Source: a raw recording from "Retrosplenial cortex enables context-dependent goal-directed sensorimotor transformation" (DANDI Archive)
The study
Thirsty head-fixed mice learn to lick for water after a brief whisker deflection, but only while one of two alternating background noises plays; licking after a tone is always rewarded. The authors image left dorsal cortex through the cleared skull to ask how context changes the flow of activity from sensation to movement.

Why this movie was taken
It is one of many sessions, here a control. Mouse PB198 carries a calcium-insensitive red protein (tdTomato, inferred), probably without ChR2, so brightness changes reflect blood, movement or stray light. The grey panel shows dF/F (-1.1% black to +4.9% white), minus each pixel's 25th percentile, without haemodynamic correction. Anterior is right, lateral up, midline along the bottom; the top right corner is outside the brain. Raw pixels are 27.8 µm; the image is enlarged 2x. Four successive 5 s trials are joined, so the picture jumps at 5, 10 and 15 s; each frame averages 5 raw frames (0.1 s). Whisker deflections: 1.0 s (pink noise, unrewarded) and 11.0 s (brown noise, rewarded); trials at 6.0 and 16.0 s have no stimulus. No lick responses were recorded; other movements are not listed. A blue laser is on for 1 s from each of these times, at a control site just off the left edge, except at 6.0 s (x 83%, y 74%).

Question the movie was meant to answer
Without a calcium indicator, what brightness changes, if any, accompany the whisker stimulus, the laser or movement, and where?

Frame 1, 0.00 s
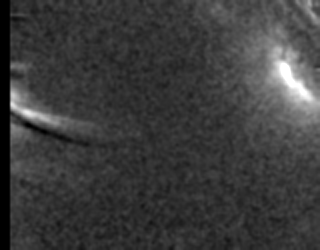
The dorsal cortex of a head-fixed, thirsty mouse is imaged through its cleared skull. A whisker deflection normally excites thalamus, then whisker somatosensory cortex, and activity can spread to whisker and tongue motor areas, where context helps decide whether the mouse licks. Here the cells carry tdTomato, whose fluorescence does not follow calcium, so spikes cannot brighten it directly. Active tissue can still change the signal through its vessels: in other work, arterioles dilate within about a second of activity, and the added haemoglobin absorbs light and dims the tissue. The coming deflection, in the unrewarded pink-noise context, and the laser test how much such non-calcium signal appears.

Before either arrives, most of the cortex is at a quiet, uniform baseline with only fine noise, so no regional blood response is evident. Two structures stand out. A posterior curved border, probably a large vessel or bone edge, pairs a bright band with a dark one, the pattern expected if the brain or skull has shifted slightly from its usual position. An intense streak at the anterolateral margin fades into a halo over frontal cortex. It is too sharp and strong for ordinary blood flow, so stray light or movement at the preparation's edge is more likely; one frame cannot separate them.

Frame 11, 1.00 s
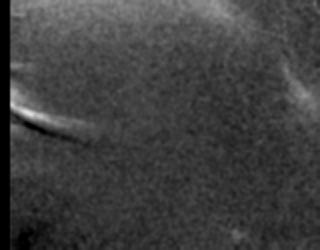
The cortical signal is already changing before the deflection, so these changes cannot be caused by the whisker stimulus or the laser. The anterolateral streak and its halo fade together within about 0.3 s, the site turns slightly darker than baseline by 0.5 s, and a weaker streak is back at 1.0 s. Blood volume rarely swings that quickly; a small movement of the mouse, shifting the preparation's edge or the light reaching it, is more likely. The posterior border keeps its paired bright and dark bands throughout, suggesting a lasting offset rather than ongoing motion.

From 0.5 s the lateral cortex brightens broadly, by about 1.5%, and stays bright. This slower rise could mean less absorbing blood there, but slight tissue displacement or stray light would look similar.

The posteromedial corner darkens briefly at 0.4 s, recovers, and darkens again at 1.0 s, as deflection and laser begin. The first dip precedes both, so the second need not be a response to either; a repeating body rhythm such as breathing is one guess. Whisker cortex shows no focal change yet.

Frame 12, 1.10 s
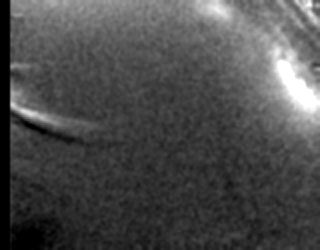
The mouse probably makes a quick movement just as the deflection and laser begin. Within 0.1 s, the weak anterolateral streak brightens beyond +4.9% and its halo spreads back over lateral frontal cortex. Fine stripes also appear outside the brain, where no cortical activity or cortical blood flow could produce them. tdTomato does not report spikes, and vessels respond too slowly for this jump, so tissue displacement or altered light at the preparation's edge fits best.

The whisker stimulus may have triggered a startle or facial movement, but the same streak was bright at 0 s with neither stimulus nor laser, so coincidence is possible. Direct laser spill is less likely: the laser's target lies beyond the opposite, posterior edge. Laser light scattered by the preparation remains possible.

The posteromedial corner reaches the bottom of its second brief dip, about 0.7 s after the first one, which came before the deflection; this darkening probably has a separate cause from the frontal flash. Whisker cortex shows no focal change, as expected without a calcium indicator this early.

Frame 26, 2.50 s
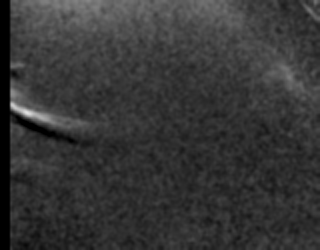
The mouse's probable movement peaks near 1.2–1.3 s and then subsides. The anterolateral streak and a second spot on the lateral margin swell together, along with a faint brightening across the cortex, then shrink. By 2.5 s only a trace of the streak remains. The stripes outside the brain also largely fade, supporting a shared cause such as displacement or altered light at the edge. Most of the decline occurs before the laser ends at 2.0 s, so steady laser spill cannot explain it; a brief startle to the deflection remains possible.

The posteromedial corner darkens again at 1.7 and 2.3 s, so it has now dipped every 0.6–0.7 s since 0.4 s, before, during and after the laser. Such regularity suggests a body rhythm. Breathing is a candidate, although awake head-fixed mice elsewhere breathed nearer 2.5 times a second (PMC6893036); a fast heartbeat undersampled by these frames could look the same.

The cortex dims diffusely between about 1.4 and 1.7 s, as the burst fades. That is early for arteriole dilation, so altered light probably contributes; lateral cortex brightens again by 2.5 s. Whisker cortex shows no distinct focal dimming, so a stimulus-locked blood response is not evident in this single trial.

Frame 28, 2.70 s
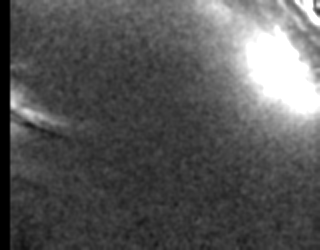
The mouse probably makes another, vigorous movement, this time without a listed trigger: the deflection came 1.6 s earlier and the laser has been off since 2.0 s. That strengthens the movement explanation and rules out direct laser light for this burst. Within 0.1 s the anterolateral margin exceeds +4.9%, with a dark patch just anterior and medial to it. By 2.7 s the bright area has spread over that patch and much of lateral frontal cortex, and the fringes outside the brain flare too.

The rest of the cortex brightens at 2.6 s, most strongly at the posteromedial corner, then largely returns by 2.7 s. Arterioles cannot dilate and recover that fast, so displacement or changed light path fits better. The posterior border's dark band thins and shortens, so its offset is not as fixed as I first suggested; the tissue is shifting during the movement. In a calcium-indicator mouse, this frontal flash could be mistaken for motor cortex activation.

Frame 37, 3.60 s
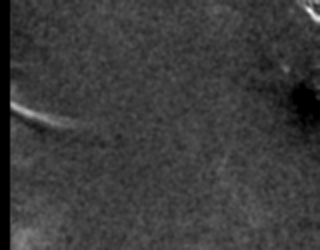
The mouse's probable movement winds down over about 0.7 s, much more slowly than the 0.1 s onset, as if a body part or displaced tissue were easing back to rest. The frontal glow retracts steadily to the anterolateral margin, leaving a narrow streak by 3.3 s and a faint one by 3.5 s, while the fringes outside the brain fade with it. That shared decay again favours displacement or stray light over frontal blood flow.

Between 3.5 and 3.6 s the site overshoots, falling below -1.1% just medial to a remaining bright speck, as the fringes flare again. A milder version followed the first fading at 0.5 s. Dilating vessels could dim tissue, but this swing takes 0.1 s and hugs the edge, so a fresh movement that shades the edge is more likely.

Medial cortex stays slightly dim from 2.8 s and recovers gradually by 3.5 s, a pace at which blood could contribute. Its posterior corner adds another brief dip at 3.3 s and is bright by 3.6 s. Whisker cortex still shows no focal change.

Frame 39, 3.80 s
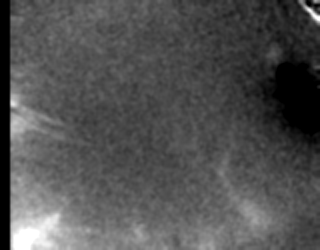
The mouse probably moves back and forth, so the preparation swings between two opposite states within 0.1 s steps. At 3.7 s the anterolateral streak is back and the dark patch beside it gone. By 3.8 s the streak is nearly lost, and a much larger patch of lateral frontal cortex falls below -1.1% while the posteromedial corner rises above +4.9%. The same pairing was present in milder form at 3.6 s, so that dimming was one phase of a repeated swing.

Opposite changes at opposite ends of the cortex fit a tilt or shift of brain, skull or illumination; blood could not leave one region and fill another this fast. The posterior border's dark band gives way to parallel bright lines, and an oblique anteromedial line, perhaps a vessel, brightens, both consistent with displaced edges. Neither deflection nor laser is present, and whisker cortex shows no distinct focus.

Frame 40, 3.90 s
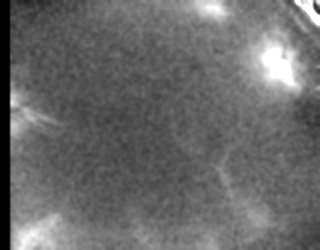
The mouse probably swings into the opposite phase of its movement. Within 0.1 s, part of the lateral frontal cortex goes from below -1.1% to above +4.9%, a jump of at least six percentage points. tdTomato does not report spikes, and no vessel could empty that fast. The second spot on the lateral margin and the fringes outside the brain flare too, as in the earlier bursts, again pointing to displacement or altered light at the edge. The deflection was 2.9 s ago and the laser is off.

The bright patch is not simply the dark one inverted: it sits more laterally and posteriorly, while a dim remnant persists at the anterior edge. The posteromedial corner falls only partly, and the posterior lines and oblique anteromedial line barely change. My single-tilt explanation therefore looks too simple; a lasting tissue offset plus a fast change in light at the lateral edge is more likely. Whisker cortex still shows no focus.

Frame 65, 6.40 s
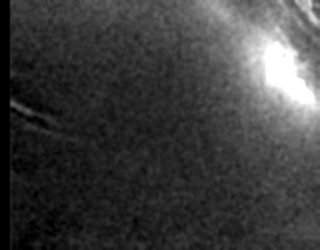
In the first trial the mouse probably does not settle. The frontal burst is gone by 4.3 s, but a dark patch appears by 4.6 s and keeps enlarging until 4.9 s, while the bright posteromedial corner fades from about +3% to +1.6%. The trial join at 5.0 s hides whether this would have become a recovery.

In the new, stimulus-free trial, the mouse probably moves again: the anterolateral margin exceeds +4.9% by 5.5 s, before the laser. At 6.1 s, 0.1 s after laser onset, the posteromedial corner flashes to nearly +4% and medial cortex brightens, then both largely return by 6.2 s, while a second bright line appears at the posterior border. Similar flashes at 2.6 and 3.8 s had no laser, so a tissue shift fits, though the laser could have prompted it. The laser now targets medial frontal cortex, which rises only with this flash; no focal change larger than about 0.1% appears there.

Much of the cortex dims between 5.6 and 6.4 s, apart from that flash. This slower, diffuse change could include arteriole dilation accompanying movement or arousal, but altered illumination remains possible, and its early start argues against the laser as sole cause.

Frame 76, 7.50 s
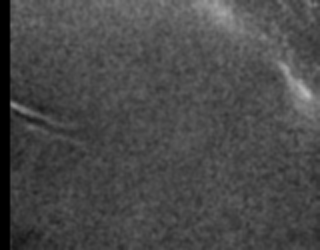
The mouse probably eases out of its movement while the cortex recovers from the preceding dimming. The anterolateral glow shrinks steadily from 6.4 s to a faint trace by 7.0 s; a small dark patch lies beside that trace from 7.1 to 7.4 s, then a thin streak returns at 7.5 s. This repeats the first trial's burst, slow decay and undershoot, without a whisker deflection. Most of the decay precedes laser offset at 7.0 s, and the medial frontal target shows no clear focal change when the laser stops.

The second spot on the lateral margin brightens as the streak's site darkens, so the two do not always swell together as I noted earlier. A single uniform change in light cannot explain that; local displacement could.

The broader cortex brightens over about a second, lateral regions first. Falling blood volume as arterioles constrict again could contribute at this pace, as could slow tissue settling. The posteromedial corner dips at 6.4 and 7.0 s, keeping the 0.6 s spacing seen in the first trial whether the laser is on or off; this rhythm, perhaps breathing or an undersampled heartbeat, runs independently of the slow recovery.

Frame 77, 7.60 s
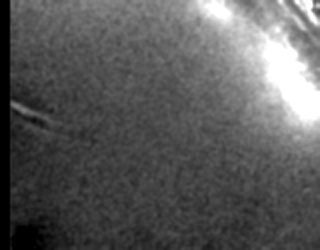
The mouse probably makes another abrupt movement, now with no whisker deflection in the trial and 0.6 s after laser offset. Within 0.1 s the thin anterolateral streak becomes a broad patch above +4.9%, with a halo over lateral frontal cortex. The second spot on the lateral margin and the fringes outside the brain flare with it, so displacement or altered light at the edge again fits better than frontal blood flow, and direct laser light is excluded.

The burst begins 2.6 s into its trial, just as the vigorous one did in the first trial. Laser offset or an unlisted trial event could have prompted both movements, although two trials may match by chance.

The posteromedial corner drops to about -1% in the same frame, but this is the next dip of its regular 0.6 s cycle, after 6.4 and 7.0 s, and so probably not part of the movement. The medial flash seen when the earlier burst began is missing here, so the tissue may shift differently from one movement to the next. Whisker cortex and the medial frontal laser target show no focal change.

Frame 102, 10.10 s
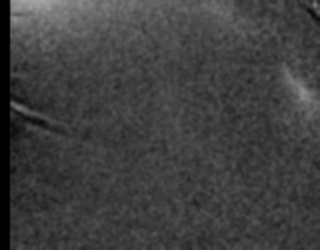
The mouse's probable movement grows until about 7.8 s, when the frontal burst merges with the second spot along the lateral margin, then winds down. The anterolateral burst shrinks to a thin streak by 8.8 s, with a small dark patch just behind it from 9.1 to 9.4 s. The second spot and the fringes outside the brain fade too, so this third burst with slow decay again fits displacement or altered edge light.

The cortex dims broadly as the burst subsides, deepest laterally at 8.5–8.7 s and still dim at 8.8 s, when little of the burst remains. It recovers by 9.3 s, and posterolateral cortex is brightest at 9.6 s. The preceding burst showed a similar sequence, but here the laser is off, so laser light is not needed. This delay suits arteriole dilation accompanying movement or arousal, though recovery within 0.5 s is quick for blood and tissue settling remains possible. The posteromedial corner keeps dipping at 8.2, 8.8 and 9.4 s throughout.

At 9.9 s the streak flashes for one frame, with no stimulus. At 10.1 s the rewarded-context trial has begun. Posterolateral cortex is bright and a faint streak is present before any deflection, so later signals there cannot automatically be credited to it.

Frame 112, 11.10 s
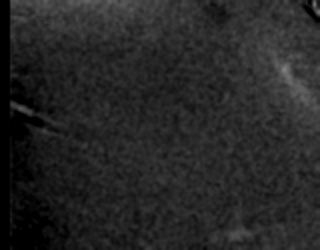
The mouse probably shifts just before the rewarded deflection and again as it arrives. The anterolateral streak fades slowly until 10.8 s. At 10.9 s its site and the second spot on the lateral margin both turn dark, 0.1 s before deflection and laser. By 11.0 s the streak is back, while the second spot stays dim. Blood could not reverse that fast, so displacement or altered edge light fits better.

As in the first whisker trial, the streak brightens around the deflection. That repeat allows for a startle, but the streak is much weaker here and the preceding swing shows the mouse was already moving. The posteromedial corner also darkens at 11.0–11.1 s, but it did so at 10.5 s, before the deflection, and has kept roughly this 0.6 s spacing through earlier trials, so the stimulus need not have caused it.

The cortex dims diffusely, laterally first by 10.9 s, too early to be a blood response to the whisker. Arousal-linked dilation or changed illumination could contribute. A small anteromedial spot beside the midline is clear again by 10.9 s, before the laser; it was also visible at 5.0–5.5 s and 9.3–9.9 s. A slightly displaced vessel or bone edge is my guess. Whisker cortex shows no focal change.

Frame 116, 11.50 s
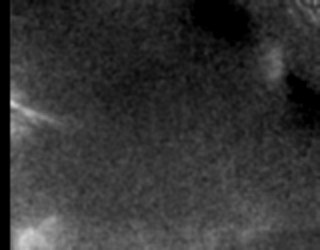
The mouse probably makes a strong movement just after the rewarded deflection. By 11.2 s lateral frontal cortex falls below -1.1% while the posteromedial corner jumps from below -1.1% to above +4.9%; by 11.3 s both areas enlarge and brightness extends along the midline. At 11.4 s a compact bright patch replaces the frontal darkness, then fades by 11.5 s between two dark patches. tdTomato does not follow spikes, blood cannot reverse this quickly, and a steady laser would not produce such swings.

The same dark-then-bright sequence occurred at 3.8–3.9 s without deflection or laser, so neither is required. In another session of this mouse, frontal darkening with a bright midline began about 0.2–0.3 s before recorded licks, so a small mouth movement that never became a recorded lick is a plausible guess here. A whisker-evoked startle also fits the timing, but the first deflection was followed by a bright burst, not darkening; one trial per context cannot show a context effect.

The posteromedial corner declines more slowly than the frontal signal reverses, again suggesting tissue offset plus fast edge-light changes. Whisker cortex brightens and dims only with its surroundings, without a focus.

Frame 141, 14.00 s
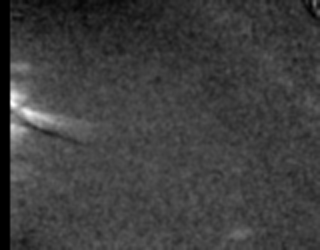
The mouse probably calms only gradually after its strong movement, and then the tissue moves back toward an earlier position. By 11.9 s the dark frontal patches are gone, with the laser still on, but the lateral margin stays dark until about 12.2 s. The posteromedial corner does not simply fade: it swings between about 0 and +2%, with dips that include 11.6, 12.2, 13.3 and 14.0 s. Between 12.5 and 12.8 s the posterior lines become a bright band paired with a dark one, as at 0 s, and stay so through 14.0 s. The preparation may therefore revisit a resting position. The laser was already off, so direct laser light cannot explain this switch.

The anterolateral streak returns at 12.4 s, peaks near 12.6 s and then fades, much weaker than before. It starts before the 2.6 s point at which bursts began in both earlier trials, so it gives little support to a trial-locked trigger.

The cortex brightens by 12.4 s, when whisker-evoked dilation should dim it. Lateral dimming from 13.2 s could include slow blood changes, but it follows the margin without a distinct whisker-cortex focus.

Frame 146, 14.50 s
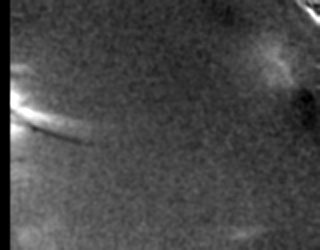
The mouse probably rests for a few tenths of a second, then moves again, 3.5 s after the deflection and 2.5 s after laser offset. Lateral frontal cortex stays near baseline until 14.3 s. A small dark spot appears near the anterolateral margin at 14.4 s and gives way by 14.5 s to a diffuse bright patch with a dark patch anteromedial to it, while the fringes outside the brain flare. Blood could not produce this reversal in 0.1 s, so displacement or altered edge light again fits better. This burst begins 4.5 s into its trial, so movements are not confined to the 2.6 s point I noted earlier.

The posterior paired bands persist through the burst, supporting a lasting offset that is separate from the fast frontal change.

Posterolateral dimming clears by about 14.3 s; falling blood volume or slow settling could explain that. The posteromedial corner climbs out of the dip it reached at 14.0 s, which fits its recurring cycle better than a slow blood change. Whisker cortex shows no focus.

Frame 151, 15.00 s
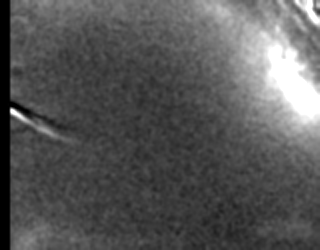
The mouse probably makes its most vigorous movement of this trial's later part, with the laser off since 12.0 s and the deflection more than 3.5 s past. At 14.6 s lateral frontal cortex exceeds +4.9% while the posteromedial corner falls to about -1.1%, a dip that comes 0.6 s after the last one and may be its regular cycle. By 14.8 s the frontal burst persists, but posterior cortex has risen above +4.9%. At 14.9 s the frontal patch collapses to a small spot beside a dark patch, with posterior cortex still bright. Blood cannot reverse this fast, and the two ends hold no fixed relationship, so a complex shift of tissue and light path fits better than one tilt. The posterior bands thin, merge and flare within these steps, and by 14.9 s a dark line lies lateral to a bright one. The bands therefore begin to reverse order during the movement itself, so they are less separate from fast movement than I said at 14.5 s.

The 15.0 s frame opens a new trial. The frontal margin is already above +4.9% and the reversed bands are now sharp, a second before the laser and without a deflection, so neither is needed. Whisker cortex shows no focus.

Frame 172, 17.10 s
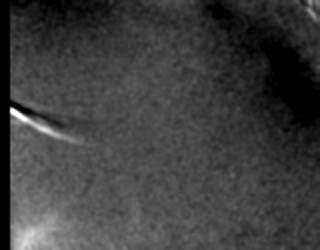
The mouse probably continues its movement into the new trial, settles, then moves again as the laser stops. The frontal patch shrinks at 15.1 s and swells again by 15.3 s; meanwhile, at 15.1–15.2 s, the posteromedial corner and midline flash and most of the cortex brightens, anterolateral motor cortex reaching about +1.7%. A change this broad and brief fits a shift of tissue or light better than blood. The burst then shrinks to a faint streak by 16.0 s, before the laser, and that streak persists at about +1% until 16.9 s. Laser light is therefore needed neither to sustain nor to end the burst.

At 17.0 s, as the laser ends, the streak breaks up, and by 17.1 s lateral frontal cortex and the posterolateral margin fall below -1.1% while the posteromedial corner brightens. Loss of laser light alone would not brighten one end while darkening the other, and a similar pairing appeared at 3.8 s and 11.2 s, away from laser offset. A movement prompted by the offset remains possible. The posterior bands barely change after 15.3 s.

Central cortex brightens gradually between 15.9 and 16.8 s; falling blood volume after movement could contribute, as could settling tissue. Whisker cortex shows no focus, as expected without a deflection.

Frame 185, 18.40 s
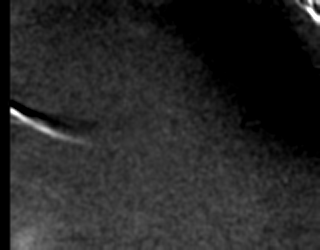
The mouse probably holds a shifted posture for about a second, while a slower blood response may add to the dimming. The darkness in lateral frontal cortex spreads along the whole lateral margin by 17.5 s and persists, so this is a sustained change, unlike the brief swings at 3.8 s and 11.2 s. The rest of the cortex dims by about 17.5 s and stays dim until about 18.2 s, a pace that suits arteriole dilation after movement or arousal. Altered illumination could do the same, and the deepest loss still follows the edge. The posteromedial corner still dips at 17.6 and 18.2 s, so its 0.6 s rhythm continues through the held posture.

From 18.3 s the cortex outside the frontal patch begins to brighten. By 18.4 s the posterolateral margin has partly recovered and the fringes outside the brain flare, so movement probably resumes; frontal cortex stays below -1.1%. The posterior bands barely change.

There is no deflection, and the darkest cortex lies far from the laser's posterior target. No bright burst is evident around 2.6 s into this trial, weakening the trial-locked trigger idea.

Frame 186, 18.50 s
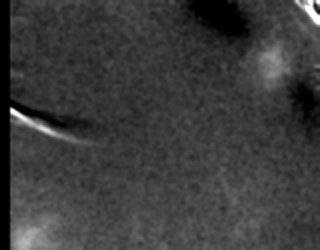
The mouse probably snaps out of the posture it has held since about 17.1 s. Within 0.1 s most of lateral frontal cortex returns from below -1.1% to near baseline, and a patch near the anterolateral margin reaches roughly +2%, with dark remnants on either side along the edge. Vessels could not clear blood from so large an area that quickly, so displacement or altered edge light must explain most of the frontal darkness. Dark-then-bright reversals also occurred at 3.8–3.9 s and around 11.4 s, the latter likewise leaving a bright patch between two dark ones.

Anterolateral motor cortex and the lateral margin brighten by roughly 0.7–0.9% in the same step, so part of their dimming was probably optical too. Central and whisker cortex change little here; they had been recovering since about 18.2 s, so a blood contribution to their dimming remains possible. The posteromedial corner brightens as well, rather than opposing the frontal change, and the posterior bands barely change, which again argues against a simple tilt.

No deflection occurs in this trial, and the laser stopped 1.5 s ago. Whisker cortex shows no focus.

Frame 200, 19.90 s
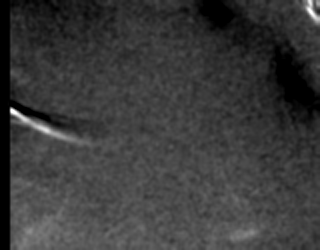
The mouse probably moves again at about 19.0 s and then eases partway back toward the posture it held before 18.5 s. The anterolateral bright patch strengthens by 18.6 s and lasts until 18.9 s, while the dark remnants on either side shrink. At 19.0 s the patch nearly vanishes within 0.1 s and a narrow dark band replaces it at the frontal edge, then widens steadily until 19.9 s. The second spot on the lateral margin almost clears at 18.9 s and darkens again. Blood could not make the abrupt step. It could produce the slow widening, but that loss hugs the margin and follows a burst, like the earlier undershoots, so gradual settling that shades the edge fits better.

Most of the cortex dips slightly at 18.7 s and recovers by 19.0 s, too fast for vessels alone. The posteromedial corner dips at 18.8 and 19.4 s, still about 0.6 s apart. The anteromedial spot beside the midline returns from about 19.1 s, more than 2 s after the laser and without a deflection, supporting a displaced vessel or bone edge.

Across four trials, whisker cortex shows no focal response, while the large changes follow edges and recur without deflection or laser. Without an indicator, movement alone probably produces signals resembling frontal activation; any blood contribution remains unresolved.

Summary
In an indicator mouse, a whisker deflection should activate whisker cortex and, when licking follows, motor areas. This mouse's tdTomato does not follow spikes, so the signal can reveal only blood, tissue displacement and light. The mouse probably moved repeatedly in every trial. Lateral frontal cortex often brightened beyond +4.9% within about 0.1 s (1.1, 2.6, 7.6, 14.6 s), and some bursts then decayed over 0.7 s or more. It also flipped from dark to bright between single frames (3.8–3.9, 11.3–11.4 s), too fast for vessels. The posteromedial corner and midline flashed with some movements (2.6, 3.8, 6.1, 11.2, 14.8, 15.1 s), and the posterior border usually shifted with them; its bands reversed order during the movement at 14.8–15.0 s. Separately, the posteromedial corner dimmed about every 0.6 s in every trial. Much of the cortex also dimmed and recovered more slowly (8.4–9.3, 17.1–18.4 s), when arterioles may have contributed. From 17.1 s the frontal margin stayed dark for over a second, largely cleared at 18.5 s, and was partly dark again by 19.9 s.

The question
The movie answers partly. Large changes occur without an indicator, mainly at the anterolateral margin, with others at the posteromedial corner, the posterior border and diffusely; tongue, jaw and anterolateral motor sites reach at most about +2%. Movement or altered edge light is the best explanation, but no movement record confirms it. Whisker cortex shows no focal response above about 0.1% to either deflection; with one trial per context, a small response or a context effect could be missed. The medial frontal laser target shows no focal change above about 0.1% (6.0–7.0 s). Neither laser nor deflection is needed for the bursts, which also occur before (0.0, 5.5, 15.0 s) and after them (2.6, 7.6, 14.5 s). Yet fast changes followed three of four laser onsets within 0.2 s (1.1, 6.1, 11.2 s), two of them with a deflection, so a startle remains possible, as does a blood contribution to the slow dimming.

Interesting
1. The posteromedial corner's 0.6 s rhythm runs through whisker and no-stimulus trials. Breathing could shift or congest tissue near the midline veins, although awake mice elsewhere breathed nearer 2.5 times a second and their hearts beat 7–13 times a second (PMC6893036), so an undersampled heartbeat is also possible. I am sure of the rhythm, unsure of its source. A breathing sensor, pulse recording and the full frame rate would decide.

2. Frontal bursts and dark swings may come from face or jaw muscle. In other work, licking, chewing and locomotion move the brain most within the skull (PMC12119086), and in another session this mouse's frontal margin darkened and its midline brightened around recorded licks. This is still a guess here. Facial video, jaw muscle recordings and imaging with the edge shielded would separate muscle, tissue and light.

3. Diffuse dimming follows or accompanies some bursts (5.6–6.4, 8.4–8.8 s), possibly arousal-linked dilation. My confidence is low, because recovery can be quick and part of the dimming near the margin cleared in 0.1 s at 18.5 s. Two-wavelength reflectance imaging with pupil tracking, averaged over many movements, would test it.

